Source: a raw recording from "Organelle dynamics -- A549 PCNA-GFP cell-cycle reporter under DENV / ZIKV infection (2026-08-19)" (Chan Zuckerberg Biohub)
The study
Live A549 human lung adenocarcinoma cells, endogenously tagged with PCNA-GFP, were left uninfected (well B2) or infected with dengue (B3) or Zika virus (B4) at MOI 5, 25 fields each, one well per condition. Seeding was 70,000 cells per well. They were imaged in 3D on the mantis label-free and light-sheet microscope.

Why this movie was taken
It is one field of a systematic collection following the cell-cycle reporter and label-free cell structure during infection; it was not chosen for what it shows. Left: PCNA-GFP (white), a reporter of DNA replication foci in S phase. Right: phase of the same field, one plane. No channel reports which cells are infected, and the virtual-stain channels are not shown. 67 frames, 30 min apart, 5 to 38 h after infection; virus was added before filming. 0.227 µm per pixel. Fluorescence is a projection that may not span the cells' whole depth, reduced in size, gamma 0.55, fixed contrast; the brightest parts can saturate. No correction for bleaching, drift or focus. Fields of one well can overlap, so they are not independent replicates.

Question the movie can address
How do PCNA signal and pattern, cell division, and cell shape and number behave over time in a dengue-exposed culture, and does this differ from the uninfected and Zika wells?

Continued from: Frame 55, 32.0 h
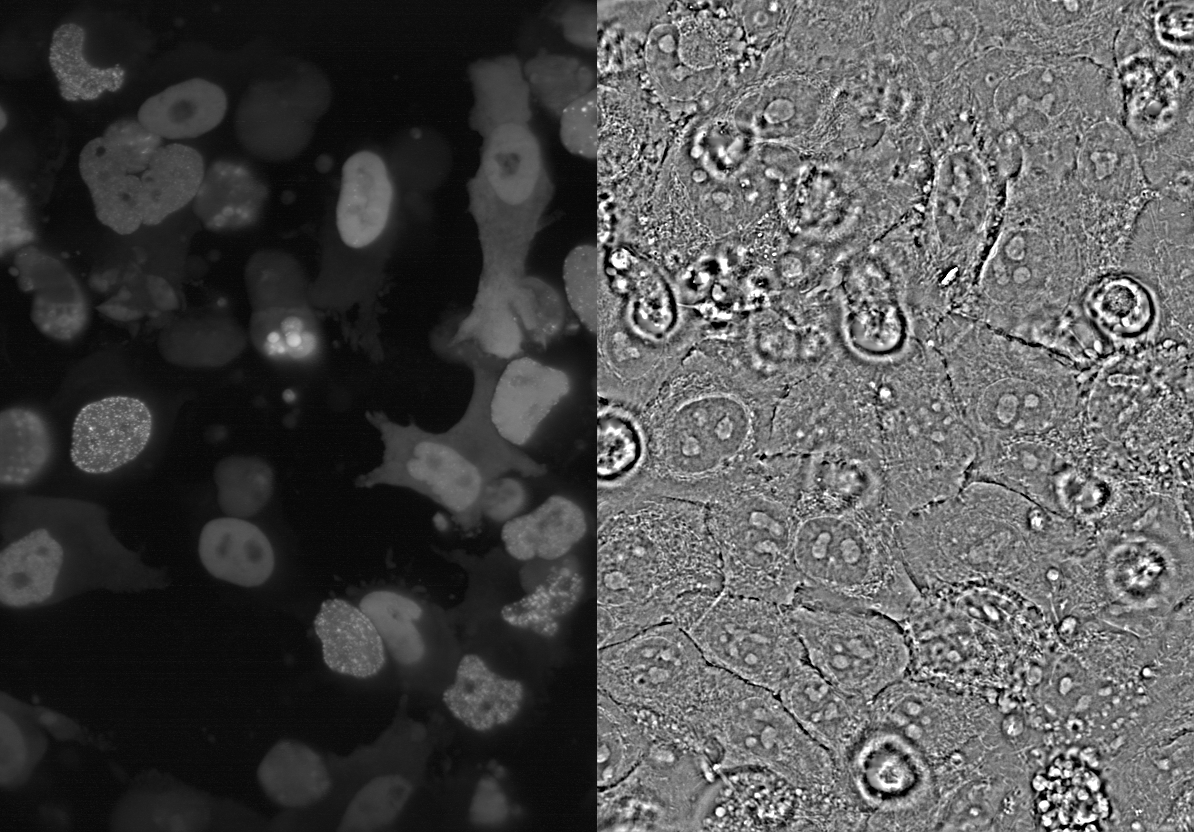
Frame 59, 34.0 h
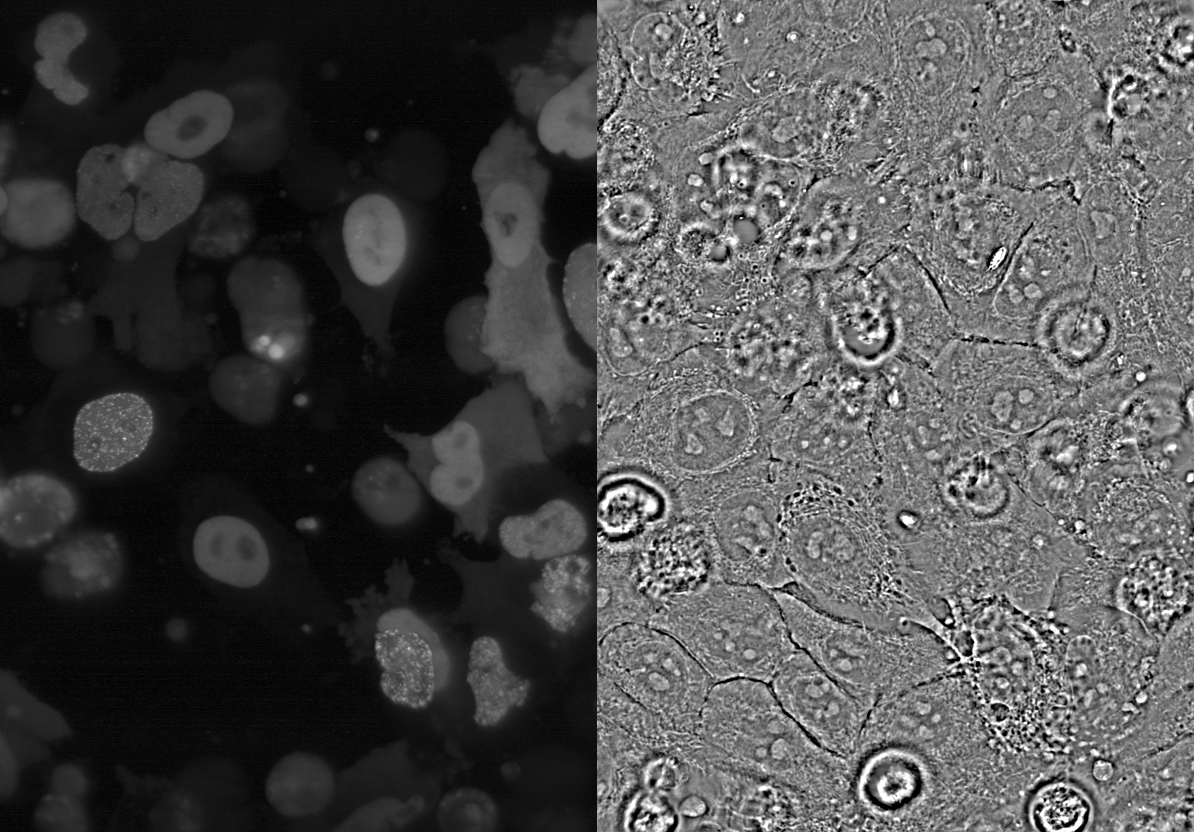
Two more cells die in this interval, while the surviving S-phase nuclei keep replicating. The angular nucleus above the star-shaped cell is gone by 32.5 h, with a refractile cluster near its site. That strengthens the idea that its sudden loss of PCNA foci at 30.5 h was stress-induced fork arrest, and this once-vacuolated cell survived about 8 h after its vacuoles first appeared. At the lower left, a flat cell with cytoplasmic PCNA contracts, blebs and packs its nuclear signal by 32.5 h, then fades to a granular, refractile corpse, again collapsing within about 30 min.

The round nucleus at the left holds dense foci throughout, 17 h after it entered S at 17.0 h. The lower-right focus-bearing nucleus slides over its diffuse neighbour without losing foci. These two are the sisters that entered S together at 15.0 h: one left S at 26.5 h, while the other is still replicating after 19 h, so S phase is very prolonged in some cells.

The curved nucleus at the upper left keeps its foci to 33.5 h, then is nearly even, narrower and lobed at 34.0 h. It showed no late-S spots, so arrest is likelier than G2 entry.

No division is clear since 32 h, but this one field cannot attribute that to dengue.

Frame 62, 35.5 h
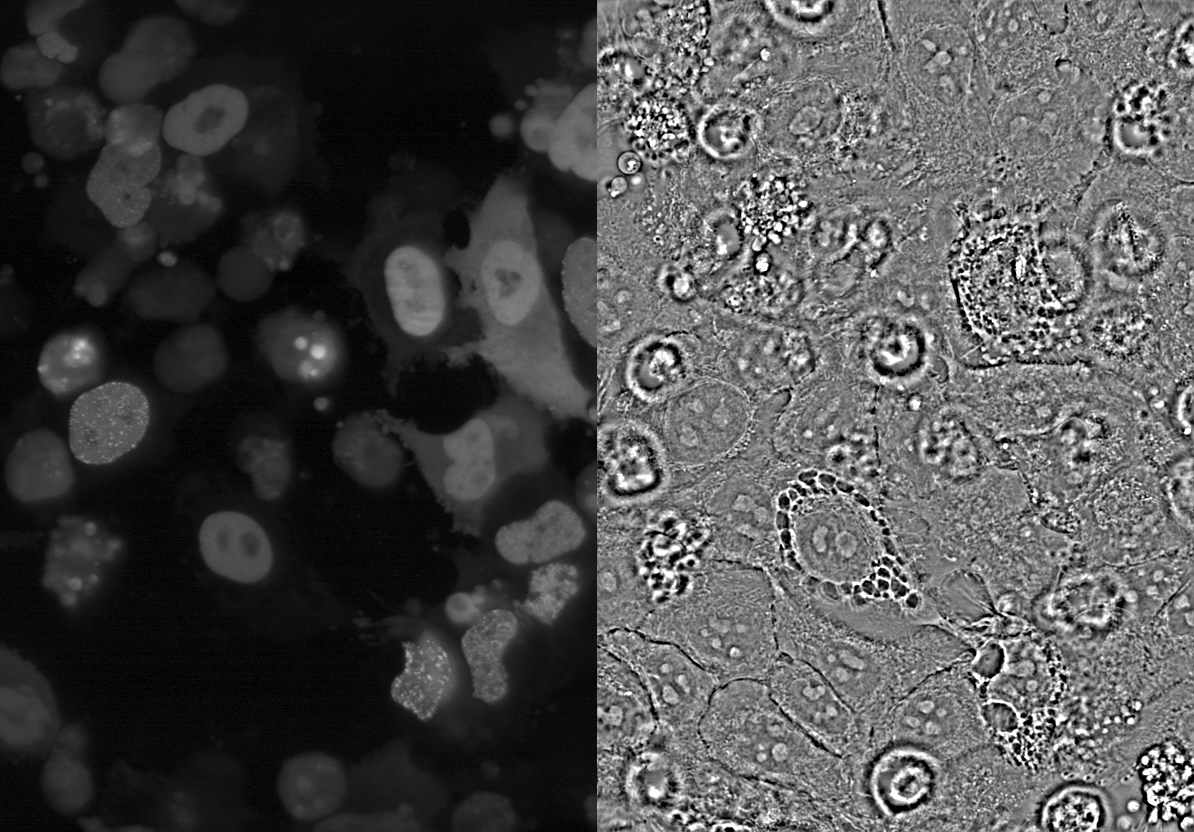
Vacuoles now swell in several living cells while others die. In the central cell, small clear vacuoles at 34.0 h enlarge and pack around the nucleus by 35.5 h, yet the nucleus stays intact. Its PCNA has been even since filming began, so this cell has not replicated in 30 h. The bright diffuse nucleus toward the upper right, in G2 since 26.0 h without entering mitosis, gains a similar halo from 34.5 h, and the lower-right vacuolated cell keeps its foci. Vacuolation therefore isn't tied to S phase. Swollen ER, as known in some flavivirus infections, or swollen endosomes could explain it; phase cannot separate them.

At the upper left, the curved nucleus that lost its foci at 34.0 h is pinched and shrunken by 34.5 h. One of two touching replicating nuclei loses its fine foci and shrinks by 35.0 h, then fragments by 35.5 h. Both suggest that replication fails before collapse. The partner keeps foci. The non-replicating sister beneath the lower-right focus-bearing nucleus also disappears by 35.5 h, probably dying after 9 h without mitosis.

A PCNA-poor cell has two rounded lobes with retraction fibres at 35.0 h, each holding a chromatin-like mass, and is flat again by 35.5 h, so it has probably divided.

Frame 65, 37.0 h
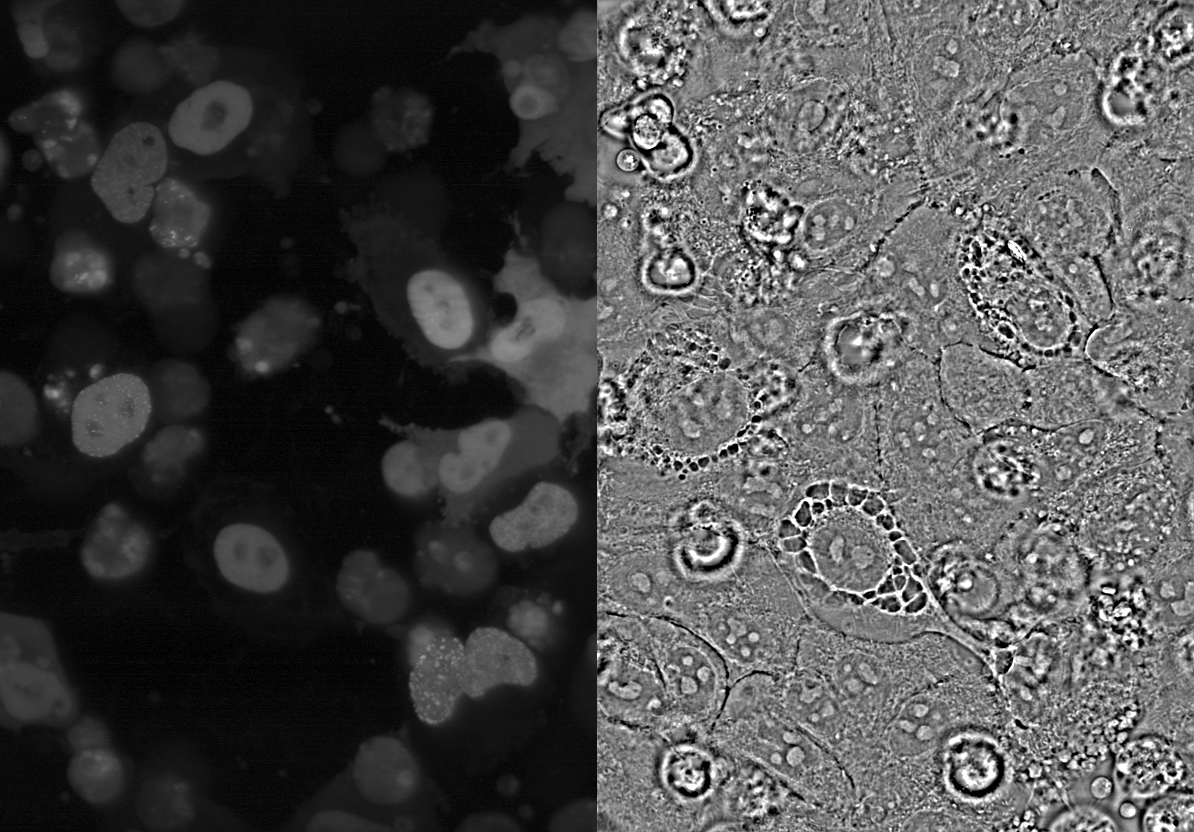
Some cells can still divide this late, even as death and vacuolation continue. Between the two cells with bright cytoplasmic PCNA and the bilobed nucleus below, a PCNA-poor cell is lens-shaped at 36.0 h with a chromosome-like bar, forms two rounded partners by 36.5 h and has flattened again by 37.0 h, as expected for daughters. At the upper-right edge, a cell rounds with retraction fibres and dispersed PCNA at 36.0 h, then respreads raggedly; this is probably mitosis, though its daughters are unclear.

Vacuoles now ring the round replicating nucleus at the left by 36.5 h, and its foci fade toward even filling by 37.0 h. It has been in S for about 20 h and showed no coarse late-S spots, so its forks have more probably stalled than finished. The central cell's vacuoles enlarge, perhaps by fusion, yet its nucleus stays intact.

At the lower right, a small nucleus with coarse foci, in S since 31.5 h, seems to have collapsed by 36.5 h, probably another S-phase death. Its neighbour still replicates, although most surrounding vacuoles have disappeared. Dengue's contribution remains unproven.

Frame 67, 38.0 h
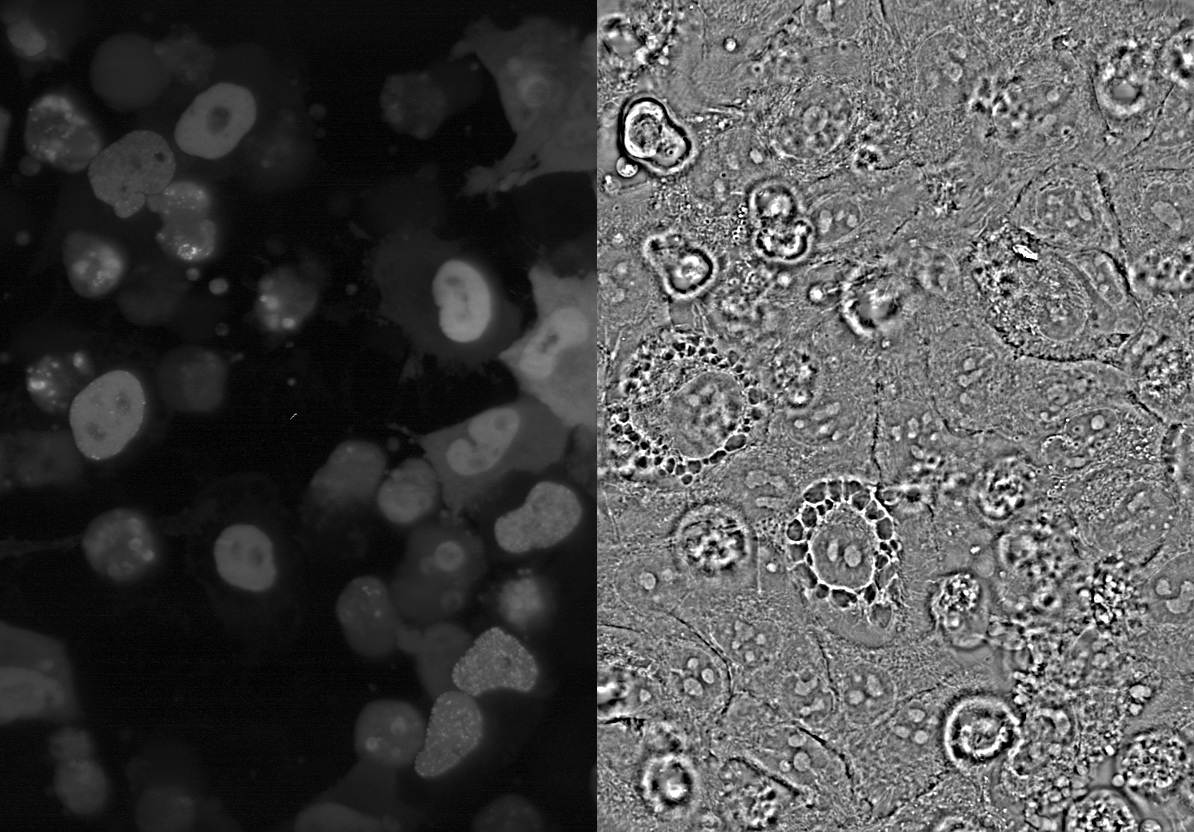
Vacuolation is now reversing in one living cell. The clear vacuoles around the bright nucleus toward the upper right shrink at 37.5 h and are nearly gone by 38.0 h, leaving granular cytoplasm. PCNA stays evenly nuclear, although the nucleus becomes indented. So vacuolation does not commit a cell to rapid death; swollen endosomes or ER could drain this way. This cell left S at 26.0 h and still has not entered mitosis 12 h later, far beyond the 2 to 4 h G2 seen early on, so it is probably arrested. The central cell instead keeps its vacuoles, contracts, and its nucleus shrinks modestly, perhaps early decline.

The vacuolated left nucleus has lost nearly all its PCNA foci, and fork arrest remains likelier than G2. At the lower right, both neighbouring nuclei are speckled at 38.0 h. They are not new entries: one has been in S since 26.5 h and the other since 15.0 h, so replication is prolonged rather than renewed. The replicating nucleus at the upper left develops small lobes, possibly the start of collapse.

No new division is clear. The film ends with slow replication persisting among many corpses, but dengue's part requires comparison with the control and Zika wells.

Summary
These A549 cells cycle asynchronously, and PCNA reports it: the clamp gathers into foci at active forks, spreads evenly through the nucleus in G1 and G2, and disperses through the cell in mitosis. From 5 to about 16 h, cells entered S, completed it and divided repeatedly; followed cells spent roughly 2 to 4.5 h in G2. Cells that began S later often failed to finish it. Some kept fine foci for about 20 h or more, and several lost them without the coarse late-S stage; some that left S did not divide for 9 to 12 h. A probable first death began at 17.5 h in a replicating cell, and by 21.5 h condensed, fragmenting nuclei supported an apoptosis-like process. Deaths continued to the end, in replicating and non-replicating cells, often collapsing within one 30-min step. After about 20 h clear divisions were almost confined to cells with very little PCNA signal, which kept dividing to 36.5 h. Large clear vacuoles appeared around some living nuclei from about 24.5 h. The culture ended as a mixture of rounded corpses, flat cells and a few replicating nuclei. Dengue is a plausible cause, but infected cells cannot be identified.

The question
Within this field, normal S-phase patterns and divisions early give way to prolonged or abandoned S phase, long G2-like periods and rising death from about 20 h. Nuclei with S-phase foci fall from about nine at 5 h, and a similar number at 21.5 h, to three or four at 38 h; clumped PCNA in corpses must not be counted. In phase, refractile, coarsely textured area rises from about 5 to 33% of this field. It rises from about 6 to 18% in a second dengue field and 5 to 34% in one Zika field, climbing in all three after about 20 h, but stays near 2 to 5% in two uninfected fields. Three uninfected nuclei followed in one field, and one in the other, took about 14 to 15.5 h for S and all ended in coarse spots; mitosis continued there to the end. The comparison therefore favours an infection-associated effect over imaging stress, and death looks similar with Zika. It remains one well per condition, the control fields are sparser, and drift and overlap prevent a reliable cell count.

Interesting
1. Several replicating nuclei lost PCNA foci without late-S spots and later collapsed (about 18.5, 21, 23.5, 30.5, 34 and 35 h), after delays from half an hour to 3 h; one that lost them at 19 h died only at 29 h. Forks may stop early in a dying or infected cell. Confidence in the order is fairly high; the cause is unknown. EdU pulses, γH2AX, a live caspase reporter and viral antigen, imaged every few minutes, could establish it.

2. Vacuoles ringed nuclei both with and without foci. In one cell they nearly vanished by 38 h without death; in the first cell they gave way to a clear zone by 29.5 h, foci went at 30.5 h and the cell died by 32.5 h. This could be swelling of ER or endosomes; the organelle and any viral link are unknown. ER and endosome markers with dengue NS3 or dsRNA staining would test it, alongside control-well counts.

3. Cells with almost no PCNA signal divided throughout (10, 21, 23 to 24, 26, 28 and 29 h, probably 35 h, and 36.5 h), while PCNA-bright cells almost stopped after 20 h. They may be untagged or weakly expressing cells that resist or escape infection. The signal difference is likely real and the division difference is suggestive; resistance is a guess. PCNA antibody, genotyping and phase-based tracking with infection staining would test it.

